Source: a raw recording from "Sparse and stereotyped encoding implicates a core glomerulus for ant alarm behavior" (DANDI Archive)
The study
The authors image odour-evoked calcium in the antennal lobe, the brain's first smell centre, of living clonal raider ants (Ooceraea biroi). Alarm pheromones, general odorants or a paraffin oil control are given, to ask how alarm pheromones are represented across glomeruli and how alike this is between individuals.

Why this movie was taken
It is one of many recordings, from the unilateral alarm pheromone set, and was not chosen for what it shows. A worker 97-104 days into adulthood (ObirOrco-QF2, 15xQUAS-GCaMP6s) received 3% 4-methyl-3-heptanol from 2.3 to 7.3 s. GCaMP6s in olfactory sensory neuron axons brightens as calcium rises. Two-photon, right antennal lobe; up is lateral, right anterior, though the picture may be rotated or mirrored. 40 volumes, 0 to 47.18 s, about 1.2 s apart; 0.385 µm per pixel. Both panels combine 8 of 33 planes (35-140 µm deep), so depth is lost. Left: fluorescence, maximum projection, dim planes brightened. Right: largest dF/F among planes against the first two volumes, black 0% or less, white +155%; falls are not shown. Sideways shifts were corrected per plane; bleaching was not. Movement or depth drift can cause speckle, patches or bright edges at right.

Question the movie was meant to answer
Does fluorescence change in the antennal lobe around the odour period, and if so where, when and for how long?

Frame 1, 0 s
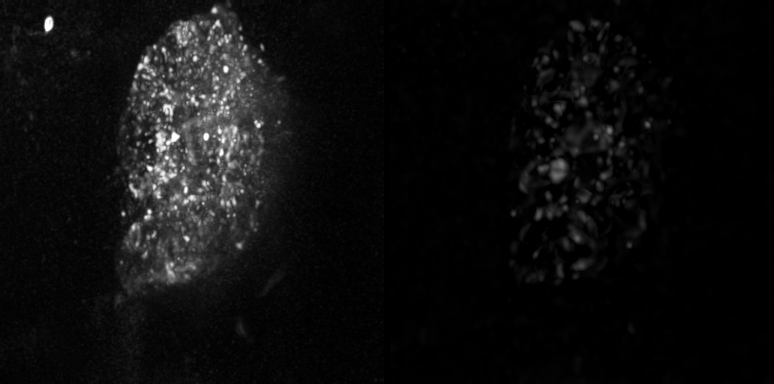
The right antennal lobe is the brain's first relay for smell. Olfactory sensory neurons run from the antenna and end here in glomeruli, small knots of neuropil where they synapse onto projection neurons and local interneurons. In insects generally, axons carrying the same odorant receptor converge on the same glomerulus, so an odour's identity becomes a spatial pattern of active glomeruli; the clonal raider ant has about 500. Odour opens receptor-Orco channels in the antenna, spikes travel down the axons, and calcium enters their terminals. GCaMP6s reports that presynaptic calcium only in Orco-positive sensory axons, so the lobe's output neurons are unseen. The experiment asks which glomeruli 4-methyl-3-heptanol, an alarm pheromone, recruits.

The lobe is now at rest, 2.3 s before odour. Sensory terminals fill its oval outline with a dense, grainy resting signal; the brightest spots probably mark axons or swellings rich in sensor, not active glomeruli. The dF/F map holds scattered weak flecks and one rounded patch about 9 µm across, plausibly glomerular. Because this volume is half of its own baseline, these mark differences between the first two volumes: spontaneous firing, noise or slight movement, but not an odour response.

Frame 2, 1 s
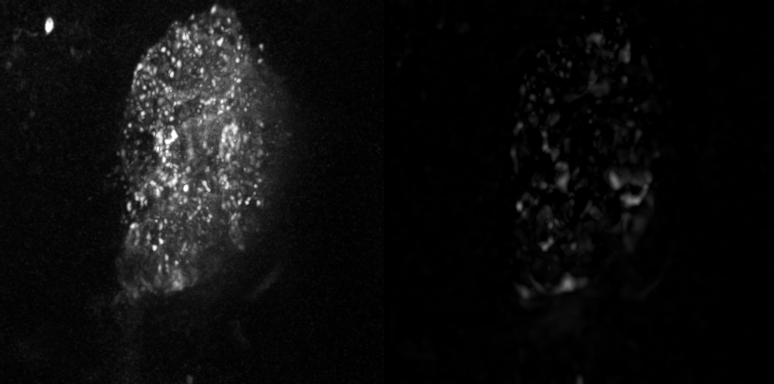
The lobe is still waiting for odour, about 1.1 s before delivery, so nothing here can be a pheromone response. The resting sensory terminals look different from a second ago: many bright puncta have vanished or been replaced across the whole lobe, and the lobe's posterior-to-anterior outline and lower border have changed slightly. Spontaneous firing in a few receptor types should brighten individual glomeruli and leave the grain of the axons in place. Such a wholesale change is better explained by the brain moving in depth, probably through pulsation or muscle activity, which brings other terminals into the sampled planes.

The dF/F crescents and bands at the presumed anterior side and medial border fit that reading, though some local calcium activity could be hidden among them. The rounded patch seen at 0 s is gone, which weakens its reading as an active glomerulus. Because these two volumes form the baseline, each shows mainly where it exceeds the other, and that baseline now blends two slightly different brain positions.

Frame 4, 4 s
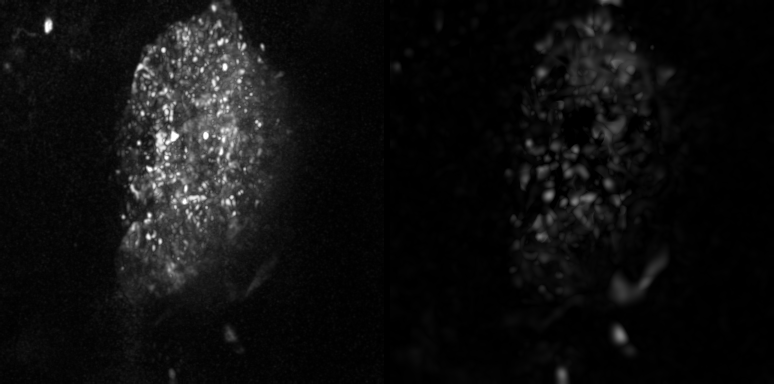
About 1.3 s into the pheromone pulse, the lobe shows no clear glomerular response; what dominates is another shift of the brain. The terminals kept nearly the same grain from 1 to 2 s, then many bright puncta were replaced at once and a notch formed in the lobe's posterior border. Elongated structures outside the lobe, on its medial side, brightened too. One was already faintly visible at about odour onset, so these are probably neighbouring tissue moving into the sampled planes rather than sensory axons filling with calcium.

The dF/F map is now more widely flecked, with small blobs through the medial half, a faint haze laterally and a curved patch near the centre. Weak calcium entry into terminals could contribute, especially to the haze, but displaced terminals would give the same speckle. The movement could be the ant reacting to odour, but a similar shift occurred before delivery, so timing alone cannot show that.

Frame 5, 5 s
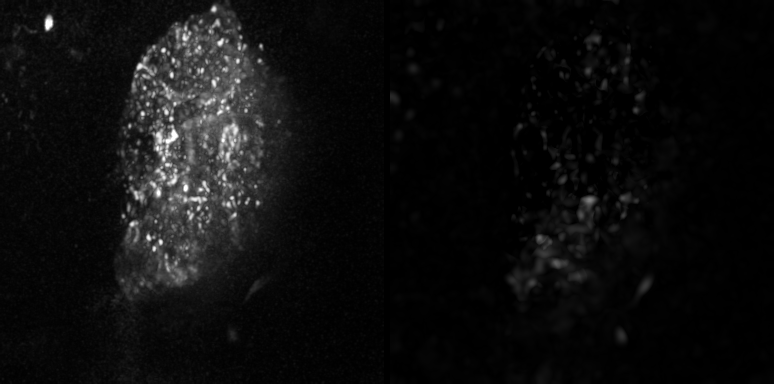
About 2.5 s into the pulse, with pheromone still arriving, the sensory terminals show no sustained, spreading calcium rise. The lateral haze and the curved central patch have faded within one volume. GCaMP6s usually releases calcium slowly, so receptor neurons still being driven should have kept their terminals bright; fast adaptation is possible, but the fading weakens the idea that the haze was calcium entry.

The brain has probably swung back toward the position it held at 1-2 s: the terminals' grain resembles those volumes more than the one at 4 s, and the elongated structures beyond the medial border have dimmed as if leaving the sampled planes.

Weak dF/F now gathers in the medial and posteromedial lobe. The most compact patch, roughly 8 by 13 µm, is plausibly glomerular in size, but it already stood in this place, about as bright, at 2 s, only about 0.1 s after odour delivery began. That is too early for a pheromone-driven calcium rise. It adjoins a bright, bar-like structure, probably an axon segment, that is also in view at 2 s, so displaced terminals explain it better than an active glomerulus.

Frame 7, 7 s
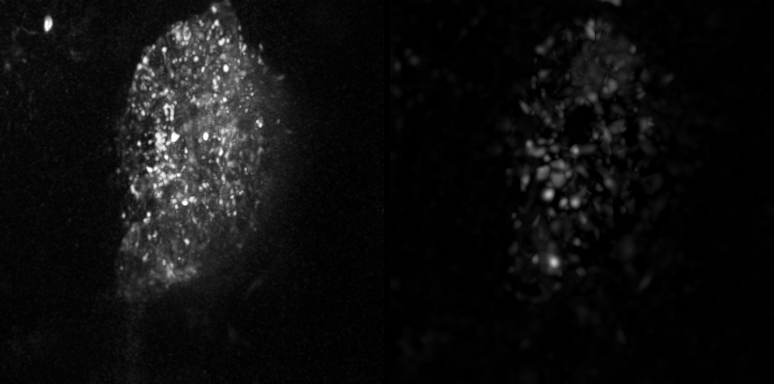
At about the end of the 5 s pulse, one posteromedial spot has become the best candidate so far for pheromone-driven calcium entry. It is roughly 5-6 µm across, was faint a volume earlier, has brightened in place and is now the strongest in the lobe; it overlies a weaker patch seen at 5 s. A build-up is what GCaMP6s would show if a few receptor types kept firing, although the fluorescence there is hardly above its 2 s and 5 s levels.

A second spot, more lateral, also brightened between 6 and 7 s, but it had already shone at 4 s and vanished at 5 s. Such coming and going follows the brain's swings rather than steady receptor firing. The medial patch present from 2 to 6 s has gone, as expected if it was displaced tissue.

The lobe has moved again: the grain of the sensory terminals rearranged between 6 and 7 s, just as many small, closely packed patches appeared across its middle. These could be glomeruli or parts of them, but such simultaneous, scattered brightening fits displacement better. The lateral haze has also returned. Whether the posteromedial spot decays smoothly after odour should be informative.

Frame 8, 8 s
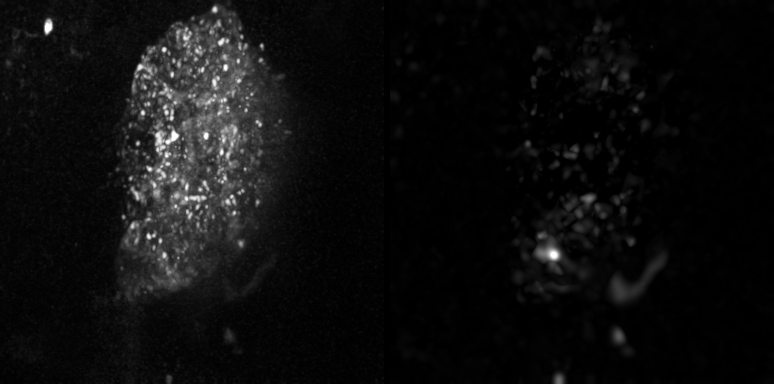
About 1.2 s after the pheromone pulse ended, one posteromedial site stands out as the best candidate for a real response. Its core, about 5 µm across, has brightened again to near the top of the dF/F scale, and a dimmer patch roughly 14 µm wide now surrounds it, plausibly one glomerulus whose receptor axons are filling with calcium. A rise outlasting delivery is possible if odour lingers at the antenna or the terminals clear calcium slowly. The core now lies about 3 µm more lateral, however, so a bright axon swelling moving into the sampled planes could contribute.

The other spot noted at 7 s has vanished where it stood, too abruptly for ordinary GCaMP6s decay, so displacement now explains it better. The closely packed patches across the middle have also faded, leaving a weaker cluster more medially. A curved structure beyond the anteromedial border has reappeared with others farther medially, supporting renewed brain movement.

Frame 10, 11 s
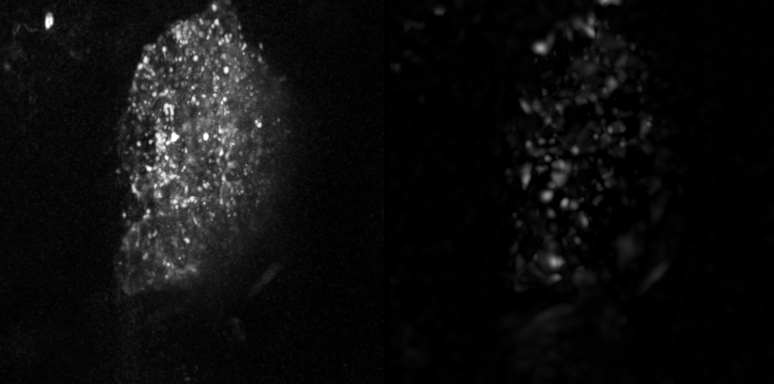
About 2.4 to 3.6 s after the pheromone pulse ended, a small glomerulus at the posterolateral edge of the lobe has probably begun to fill with calcium. A patch roughly 4 by 6 µm brightened there at 10 s and again at 11 s, while the axons around it kept their places. In another trial with this ant, the related alarm pheromone 4-methyl-3-heptanone lit the same spot from about 5 s. The start is late here, but earlier whole-lobe recordings in this species took peak responses from volumes 9-14 [PMC11265976], which includes this one.

The posteromedial core held with its surrounding patch until about 10 s and had largely disappeared by 11 s. The terminals' grain changed about as much from 8 to 10 s as from 10 to 11 s, so the core survived one movement and was lost in the next; calcium clearance and displacement both remain possible. The dimmer spot left behind lies about 4 µm more medially, close to a neighbour already present at 10 s, so it need not be the same terminals.

The many small patches that rose together in the posterior half are probably mostly displacement, because the grain now resembles that at 7 s, when similar patches were lit.

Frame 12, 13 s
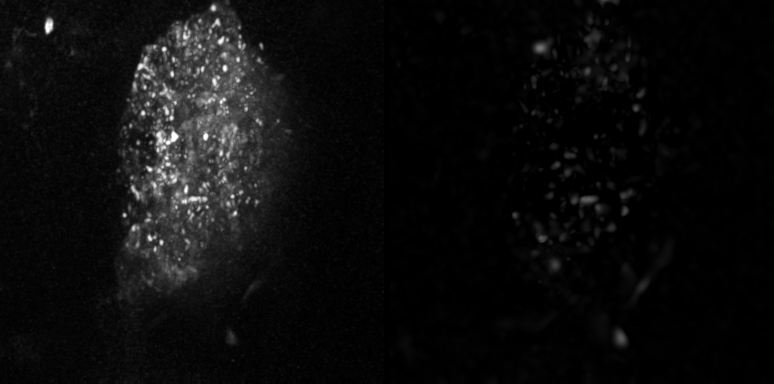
The posterolateral-edge glomerulus has passed the test of persistence, about 6 s after the pheromone pulse ended. At 13 s the brain swung back near the position it held at 8 s, and most of the small patches scattered through the lobe, still present at 12 s, faded or vanished within one volume. The edge patch stayed lit and only dimmed somewhat. At 8 s, with much the same axons around it in view, it was barely visible, so calcium held in one receptor type's terminals explains it better than displacement.

The scattered patches behaved differently. Terminals clearing GCaMP6s calcium would be expected to dim more gradually and keep their grain, but the grain rearranged as these patches went. The curved tissue beyond the anteromedial border also swelled at 12 s and then shrank back, which supports movement. They are therefore not a broad late response.

The dim posteromedial spot left at 11 s held its place to within about 1 µm and is weaker now. Slowly falling calcium could look like this, as could drifting partly out of the sampled planes. The short bar of signal in the medial half matches the bright elongated structure seen earlier, probably an axon segment brought back into view.

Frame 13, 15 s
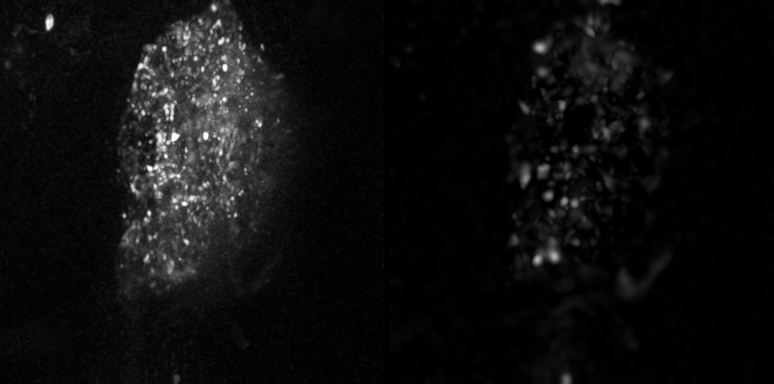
About 7 s after the pheromone pulse ended, signal rose again at many sites across the lobe within one volume, and brain movement explains most of this better than renewed receptor firing. Compact patches appeared through the posterior half and the lateral haze returned, just as the grain of the terminals was replaced in many places. Beyond the medial borders, where tissue is presumably not sensory axon, one bright spot disappeared, another appeared and the elongated structure broadened, again suggesting a depth shift. The posterolateral-edge glomerulus, which had stayed lit before this shift, is bright again; as it persisted through both positions, its calcium has probably not cleared.

The posteromedial site changed course. Its single dim spot has given way to a bright pair about 7 µm apart, the nearer roughly 3 µm more lateral. Falling calcium in one glomerulus should not rebound and move like this, so the slow decay suggested at 13 s is now unlikely. The pair's posterior member overlies a bright axon swelling already in view there at 0, 7 and 11 s. It is now somewhat brighter than in those volumes, so either a little more of it lies in the sampled planes or its calcium has begun to rise.

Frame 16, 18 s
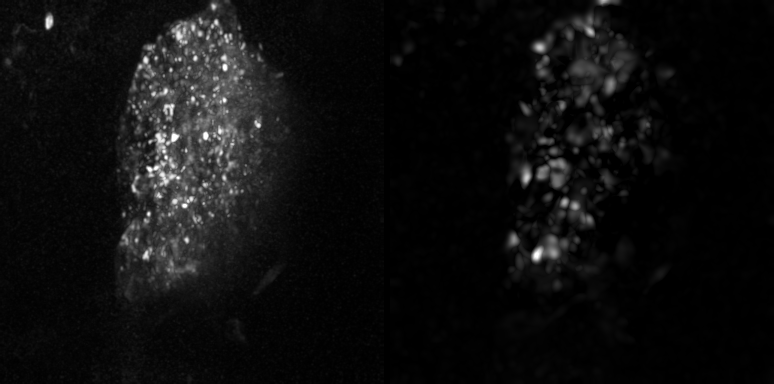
The antennal lobe appears to be swinging between two positions, 8-11 s after the pheromone pulse ended. A double-lobed patch in its posterior half, roughly 10 by 14 µm and glomerular in size, brightened at 16 s, dimmed at 17 s and returned in nearly the same form at 18 s. A patch in the lateral lobe did likewise, while the curved tissue beyond the anteromedial border did the opposite, strongest at 15 and 17 s. Sensory terminals could fire in bursts, but receptor firing should not alternate with tissue outside the lobe. Rhythmic movement, perhaps pulsation or breathing sampled every 1.2 s, explains both better.

Two sites rise beneath this swing. The posterolateral-edge glomerulus stayed lit in every volume and was strongest at 17 s, as slow GCaMP6s signal in its terminals would be. In the posteromedial pair, the posterior member is now the brightest spot in the lobe. Its axon swelling has kept its place and is roughly three-quarters brighter than in similar volumes before 12 s, so calcium has probably risen in it; a slow shift into the planes is less likely. A posterior-edge patch and two adjacent spots between these sites also keep their places.

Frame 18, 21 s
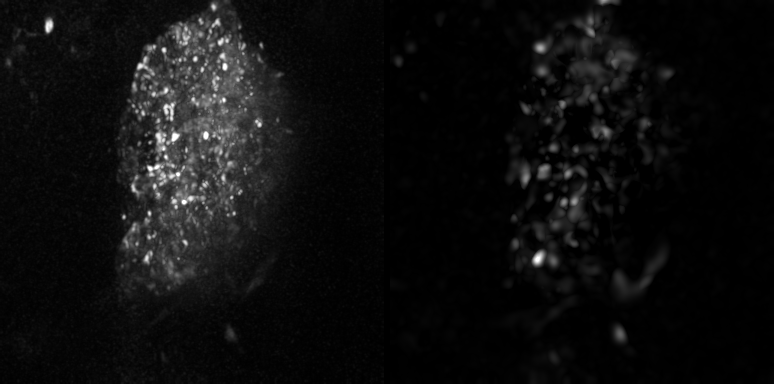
About 11 to 13 s after the pheromone pulse ended, the brain held one position and then shifted again, and the sensory terminals show no broad calcium rise. Between 18 and 19 s their grain stayed nearly the same, and the double-lobed posterior patch kept its shape. By 21 s that patch had broken into fragments, while the curved tissue beyond the anteromedial border strengthened and a spot farther medially became distinct. This opposite behaviour again supports movement between positions, but the swing is less regular than the 18 s note implied, since the patch did not dim at 19 s.

The posterior member of the posteromedial pair, about 5 by 8 µm, stayed bright and within roughly 2 µm through the shift, as its partner faded. Its axon swelling stood in the same place before odour and is now well over half as bright again, so a lasting calcium rise in one receptor type's terminals is likelier than a swelling merely moved into view. It began about 7 s after delivery ended, so its link to the pheromone is uncertain. The posterolateral-edge glomerulus remains lit, below its 17 s peak.

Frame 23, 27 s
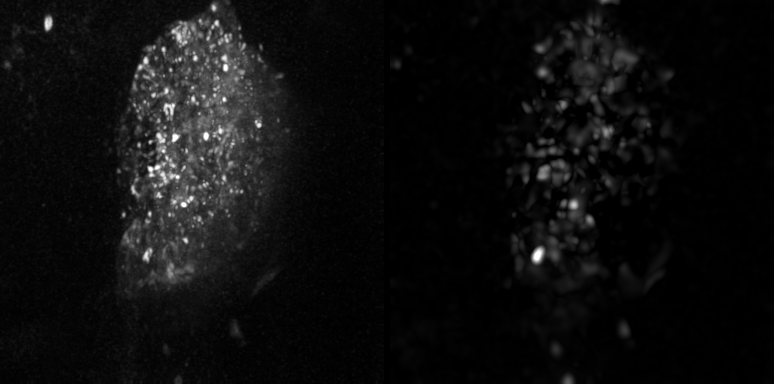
About 14 to 19 s after the pheromone pulse ended, the lobe seems to have settled near a new position, with only small swings, and its sensory terminals show no new broad calcium response. Most fluorescent grain now stays in place. The double-lobed posterior patch re-formed within one volume at 22 s and lasted to 27 s, switching between two slightly different forms at 22 and 24 s versus 23 and 25 s. A spot well beyond the medial border brightened and dimmed in the same alternation, which supports the rhythmic movement proposed at 18 s and questioned at 21 s.

The posteromedial site stayed near the top of the dF/F scale and moved less than 2 µm. Its axon swelling is now nearly twice as bright as in the volumes before 12 s, and neighbouring puncta have not changed with it. Calcium is therefore probably held high in this terminal, although a slow depth drift could add to it. The posterolateral-edge glomerulus is dimming slowly, as clearing calcium would. At 27 s the posterior-edge patch faded as new spots appeared beyond the medial border, probably another small shift.

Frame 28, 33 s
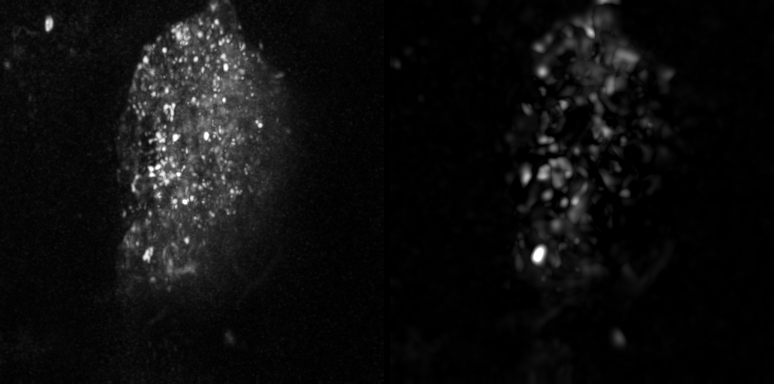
About 20 to 25 s after the pheromone pulse ended, the lobe is holding its displaced position with small swings, and its sensory terminals show no broad calcium response. The fluorescent grain stays largely in place. The posterior-edge patch that faded at 27 s was back by 28 s and persisted, so its loss was a brief shift rather than the end of activity. The double-lobed patch beside it kept its site but varied in form, clearest at 29 and 33 s.

The posteromedial site remained near the top of the dF/F scale, moving about 1 µm. Its swelling has stopped brightening and holds a plateau at about twice its early brightness, as a terminal would if calcium entry and clearance now balance. The posterolateral-edge glomerulus has fallen to about half its 17 s peak, a decline that fits slow calcium clearance in its terminals.

A smooth haze around two spots just anterolateral to the posteromedial site grew at 28-29 s, then narrowed by 33 s. Late spontaneous firing in one glomerulus could do this, but the curved tissue beyond the anteromedial border also dimmed sharply between 31 and 33 s, so movement probably contributes to the haze's narrowing.

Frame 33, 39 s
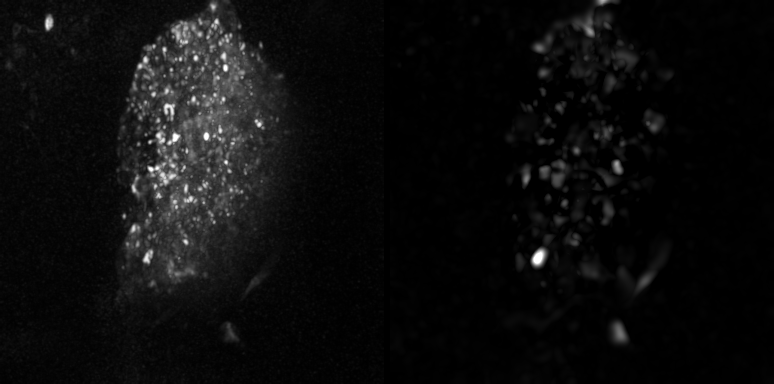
About 26 to 32 s after the pheromone pulse ended, axon terminals in the mid-lobe have probably filled with calcium. At 34 s two adjacent puncta, about 3 µm apart, lit within one volume while most puncta around them kept their places, and their signal, about 4 by 7 µm, grew to 38 s and persists. Displacement should have changed the neighbours too. In two other alarm-pheromone trials with this ant, a glomerulus within about 4 µm of here responded, one of them to the same odour from about 11 s. Here it starts so late that a spontaneous burst is as plausible as a delayed response.

A second, fainter patch, roughly 8-9 µm wide, has emerged at the anterior border and also persists, so local activity is possible there.

Elsewhere the lobe is still swinging. The double-lobed posterior patch dimmed at 34 s, recovered by 35 s and weakened again at 39 s, while the curved tissue beyond the anteromedial border was strongest at 34 and 39 s. The haze near the posteromedial site swelled at 35 and 38 s, then vanished within one volume as patches across the lobe dimmed together; movement explains this better than late firing. The posteromedial site stayed near the top of the scale within about 2 µm.

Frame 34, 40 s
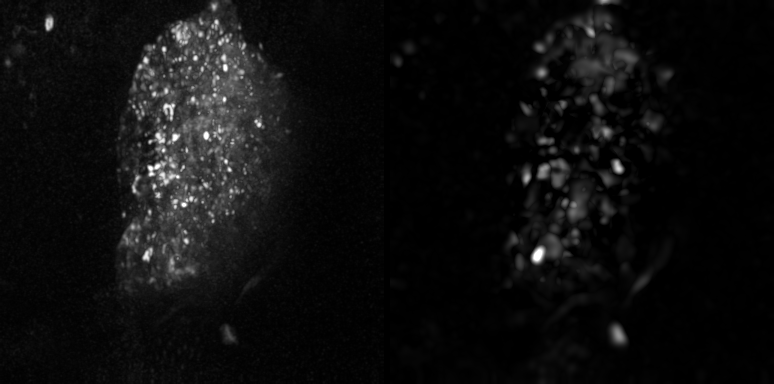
About 33 s after the pheromone pulse ended, the lobe appears to have swung back, and signal has returned in its sensory terminals at sites that dimmed at 39 s. The 39 s shift therefore hid them for about one volume.

The haze anterolateral to the posteromedial site has re-formed, now roughly 10 by 20 µm, while the lateral haze and the double-lobed posterior patch have strengthened. The curved tissue beyond the anteromedial border weakened at the same time, the opposite behaviour seen in earlier swings. Spontaneous bursts in several receptor types could brighten terminals this quickly, but so many sites recovering together as outside tissue changes fits movement better.

The posteromedial site, the mid-lobe spot and the anterior-border patch stayed lit and nearly in place through both volumes. Signals that hold steady while their surroundings swing are the ones most likely to be calcium in a few receptor types' terminals.

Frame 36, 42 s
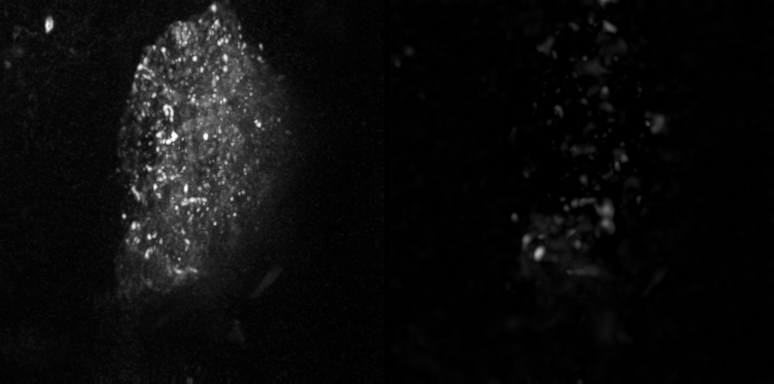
About 34 to 35 s after the pheromone pulse ended, the brain lurched out of the displaced position it had held for many seconds, and most of the lobe's apparent signal went with it. From 40 to 41 s the terminals hardly changed, apart from the haze beside the posteromedial site breaking up. By 42 s the double-lobed posterior patch, the mid-lobe spot and most of the lateral haze had gone together, while the fluorescent grain rearranged and tissue beyond the medial border dimmed. GCaMP6s in sensory terminals should not clear everywhere within one volume, so these terminals left the planes; for the mid-lobe spot, that explains its loss now but not its sudden appearance at 34 s.

The bar-like structure, probably an axon segment, has returned in the medial half, much like that at 13 s, so the brain is probably near that earlier depth. A patch beside it, about 8 by 15 µm, has strengthened.

The posteromedial site kept its place but dimmed clearly, as part of the swelling left the planes. It is still far brighter than at 6, 8 or 13 s, when the lobe lay in a similar position, so calcium there has probably risen. The anterior-border patch also remains visible.

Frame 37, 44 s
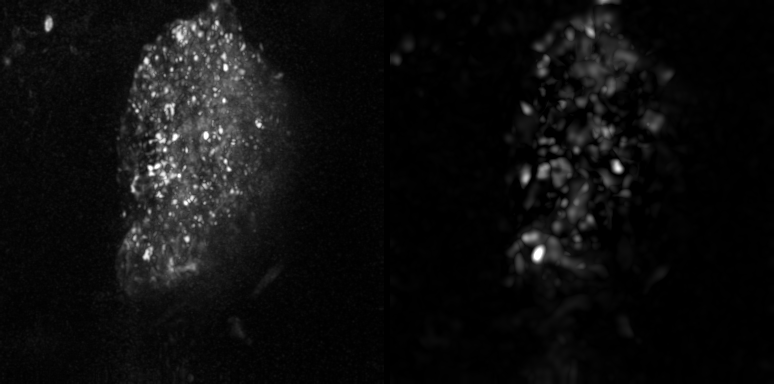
About 36 s after the pheromone pulse ended, the brain has probably swung back to its long-held displaced position, and the terminals that went dark at 42 s are bright again. The lurch was therefore a brief excursion rather than a lasting exit. Within one volume the double-lobed posterior patch, the posterior-edge patch, the mid-lobe spot and the lateral haze reappeared. The bar-like structure and the patch beside it vanished just as abruptly, while the lobe's grain rearranged. Receptor neurons could fire together this late, but activity alone would not restore the same shapes while removing an axon segment from view.

The mid-lobe spot returned to the same place at least as bright as before, so its terminals had only left the planes and were still filled with calcium. The posteromedial site likewise returned to the top of the dF/F scale. Movement explains its dip, but not its gradual brightening in place since 15 s, so some lasting local calcium rise remains the better reading.

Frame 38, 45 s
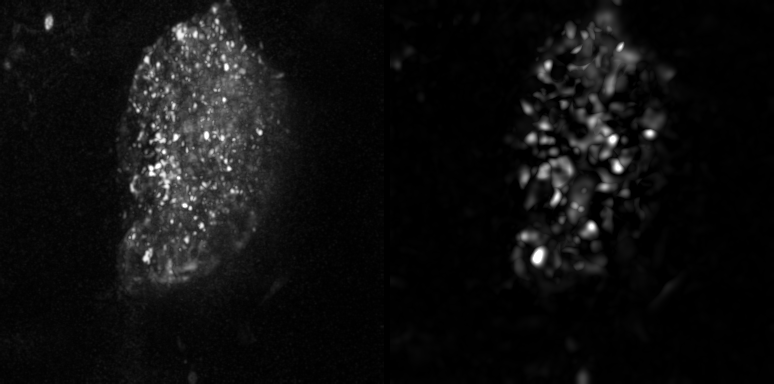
About 37 s after the pheromone pulse ended, the brain has probably shifted to a position unlike any it held before, and new bright spots have appeared across the lobe. Several compact spots, each roughly 5-8 µm across, arose within one volume in the middle, at the anterior side and in the medial half. Meanwhile the medial border became sharper and rounder, and the curved tissue beyond the anteromedial border thinned and moved farther medially. Spontaneous firing could light some terminals this late, but simultaneous changes outside the lobe favour displacement.

The double-lobed posterior patch and the mid-lobe spot kept their places and brightened slightly, while the haze beside the posteromedial site broke up and the posterior-edge patch dimmed. Neighbouring sites therefore changed in opposite directions, as expected if terminals enter and leave the planes. The posterolateral-edge glomerulus, already faint, has lost its patch. The posteromedial site remains bright and in place, so it shows no decay yet, unlike a brief odour response.

